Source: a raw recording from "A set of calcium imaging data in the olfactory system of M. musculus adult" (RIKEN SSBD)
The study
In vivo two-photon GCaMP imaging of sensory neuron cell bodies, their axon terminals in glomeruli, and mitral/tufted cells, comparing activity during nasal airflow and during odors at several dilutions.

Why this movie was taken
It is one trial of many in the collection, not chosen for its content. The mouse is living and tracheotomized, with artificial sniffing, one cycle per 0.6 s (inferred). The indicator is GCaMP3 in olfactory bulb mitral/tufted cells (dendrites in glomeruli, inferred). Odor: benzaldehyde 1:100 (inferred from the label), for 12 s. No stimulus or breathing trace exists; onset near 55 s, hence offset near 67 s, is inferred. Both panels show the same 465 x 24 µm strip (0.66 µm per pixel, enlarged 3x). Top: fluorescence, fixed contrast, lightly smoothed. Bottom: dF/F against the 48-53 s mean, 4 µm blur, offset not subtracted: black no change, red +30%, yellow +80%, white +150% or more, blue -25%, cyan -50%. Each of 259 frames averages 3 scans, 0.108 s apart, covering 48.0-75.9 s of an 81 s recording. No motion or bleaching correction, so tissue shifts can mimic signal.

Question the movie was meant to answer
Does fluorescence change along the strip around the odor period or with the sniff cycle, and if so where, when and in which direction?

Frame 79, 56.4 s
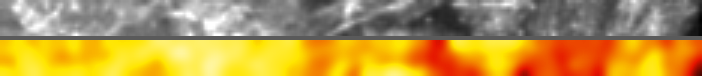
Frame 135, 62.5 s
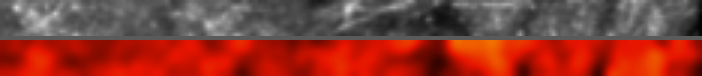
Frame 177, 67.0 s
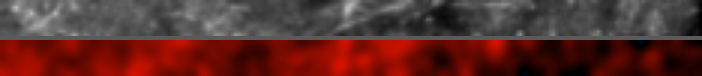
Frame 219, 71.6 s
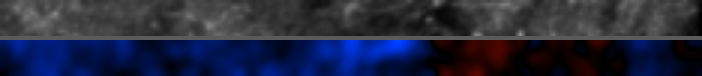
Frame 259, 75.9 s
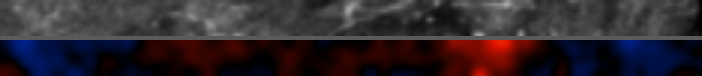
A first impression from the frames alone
Post-odor undershoot follows the late sustained response, not the initial peak. Seen: the fibres respond less than the inner zone at 55.4-56.8 s but hold their level through about 63-66 s, then fall deepest, with the dip strongest along the brightest fibres at 67.9-70.3 s and recovery through 75.9 s. The inner zone peaks highest, adapts most, is still slightly positive at 67.9-68.7 s and dips less and later. Inference: if undershoot came from adapted sensory input, the most adapted zone should dip most, yet here the least adapted one does. That suggests a process that accumulates with sustained postsynaptic activity, such as an afterhyperpolarisation or feedback inhibition recruited by prolonged firing. The notes favour reduced sensory input and do not draw this comparison. A small focus shift away from bright thin fibres would also give a fibre-shaped dip, and is the main alternative.

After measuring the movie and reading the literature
Fibres dim below baseline after odor ends
In all four trials from one spot in a mouse's olfactory bulb, a set of fibres became dimmer than its resting level for seconds after a 12-second odor, with a weaker sniff-by-sniff flicker, but trials with a stronger late response did not have deeper dips.

When benzaldehyde ends near 67 s (inferred), calcium fluorescence in the oblique fibres drops below its pre-odor level in 4 of 4 trials of this field (-15, -33, -30, -21%). In the main movie the first reader's contrast is there: the fibres peak lower than the inner zone (136 vs 173%), hold 55 against 40%, then fall to -33% while the inner zone is still near baseline and later reaches -9%. Two parts need correction. The fibres are not the least adapted region, and they are the deepest region in only 3 of 4 trials, or 2 of 4 in the colour scale, because ranking depends on an unknown detector offset.

Controls that would settle the cause are missing: a blank trial, sensory terminals, an inert label, a sniff trace. Focus is unlikely but not excluded. Fibre width is unchanged, yet some bright puncta change by 13-20%.

The proposed rule, that dip depth grows with late sustained activity, is not supported. Deeper dips do lie where plateaus are higher in 4 of 4 trials, and plateau beats peak in 3 of 4. But this is not beyond spatial smoothness in 3 of 4 trials and weakens without the fibres. Across trials the fibres go nearly the other way: absolute plateau is constant while the dip varies twofold. Another region sustained over 60% in trial 3 and did not dip. Adaptation also fails as a simple predictor over all tiles, but outside the fibres its sign is as adaptation predicts in 4 of 4 trials, and a slow tail may mask the inner zone's dip. So reduced sensory input is not excluded.

During the dip the fibres' sniff rhythm weakens: as a fraction of brightness it goes 11 to 8, 11 to 4, 9 to 4 and 7 to 2%. Dip depth and rhythm loss correlate on separate pixel rows in 4 of 4 trials (0.36-0.63), less on disjoint time windows (0.12-0.65). Plateau does about as well on the same rows, and one region dipped while its rhythm grew. Reduced ongoing activity is the simplest reading; indicator nonlinearity or black level may exaggerate it. Sensory adaptation, bulbar inhibition and afterhyperpolarisation are untested.

The nearest opened paper, PMC8059884, already reports mitral/tufted suppression with reduced glutamate input. What is left is a seconds-long aftermath with weaker sniff-locking, in one field, one odor, probably one mouse. The probable source paper could not be opened.

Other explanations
1. Undershoot accumulates with sustained postsynaptic activity (first reader). For: deeper dips lie where plateau is higher in 4 of 4 trials (rho -0.37 to -0.63), and plateau beats peak in 3 of 4; with peak and F0 in the regression, plateau stays negative in 4 of 4. Against: circular-shift p is 0.20-0.45 in 3 of 4 trials, and without the fibres rho is -0.03, -0.16, -0.12, -0.36. Across trials fibre dF/F plateaus 73, 55, 54, 67% go with dips -15, -33, -30, -21%, i.e. nearly the reverse (both share the baseline); absolute plateau does not predict dip (r -0.02). Region 312-345 um in trial 3 has a 61-66% plateau and rises 12%. Likelihood as the general rule: 0.2. Firing or inhibition was never measured.

2. Dip follows adaptation. All tiles: rho 0.12, -0.10, 0.02, 0.14 (sign: negative means more adapted dips more). Without the fibres it is -0.14, -0.44, -0.30, -0.10, the predicted sign in 4 of 4 but untested for significance. The inner zone crosses baseline 0.8-2.0 s after the fibres, so a slow tail may hide its dip. Sensory adaptation is therefore not excluded.

3. Focus shift or tissue motion: 0.10. Fibre width unchanged, dip returns or nearly returns to baseline (trial 1 even +2% at 73-76 s), but some puncta change by 13-20%.

4. Bleaching or baseline drift: 0.05 for the fibres (abrupt start, recovery); could add to the flat dip of region A. Only 7 s of pre-odor baseline are in the excerpt.

5. Processing. Averaging 3 scans (0.108 s) and 4 um blur cannot create a dip lasting seconds, and 5-6 frames per sniff cycle resolve the rhythm. The unsubtracted offset in colour and unknown black level in gray do change the depth and the ranking of regions (3 of 4 vs 2 of 4 above).

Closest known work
Nearest: PMC8059884 (opened). Same: mitral/tufted signals can fall below baseline, usually with reduced glutamate input, with OSN adaptation offered as one cause. Differs: short odors, suppression scored from onset to 0.5 s after offset. Left as new: seconds-long dip after a 12 s odor, with weakened sniff-locking, in one field.
PMC4585128 (opened): 30 s odor reduces later glomerular odor responses for minutes, attributed to reduced peripheral input. Differs: tests odor responses, not resting or sniff-locked signal.
PMC8474650 (opened): the bulb contributes to mitral/tufted adaptation to repeated pulses; no undershoot in passages read.
PMC13116878 (opened): basal glomerular activity is partly airflow-driven and glomerulus-specific; no short-term post-odor time course in passages read.
PMC7378796 (opened): sniff-locking of OSNs and mitral/tufted cells; no odor aftermath in passages read.
PMC3578271 (opened): continuously active juxtaglomerular neurons inhibited during odor, resuming quickly at offset; opposite time order.
PMC4463813 (opened): mitral AHP in slices; passages read describe an early component under 25 ms, much shorter than this dip.
PMC3610170, PMC4219419, PMC4672005 (opened): no such undershoot in passages read.

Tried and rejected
- First regression script failed on syntax; rerun in a check.
- Plateau as the driver: spatial trend in 4 of 4 trials, but not beyond the shift null in 3 of 4 and near zero to weak without fibres.
- Within-region across-trial correlations (28 values, confounded by shared baseline): dip with plateau 0.32, peak 0.44, sniff loss 0.52; tiles across trials 0.38 and 0.24 for plateau and peak. Positive signs are opposite to the first reader's rule.
- Dip vs absolute plateau across trials: r -0.02; p values from tiles are not used because tiles are not independent.
- Dip-sniff-loss rho 0.86 not claimed, because it weakens on disjoint windows or rows.
- Clean focus control from puncta: not achieved.
- Searches for a printed plateau-undershoot comparison found none.

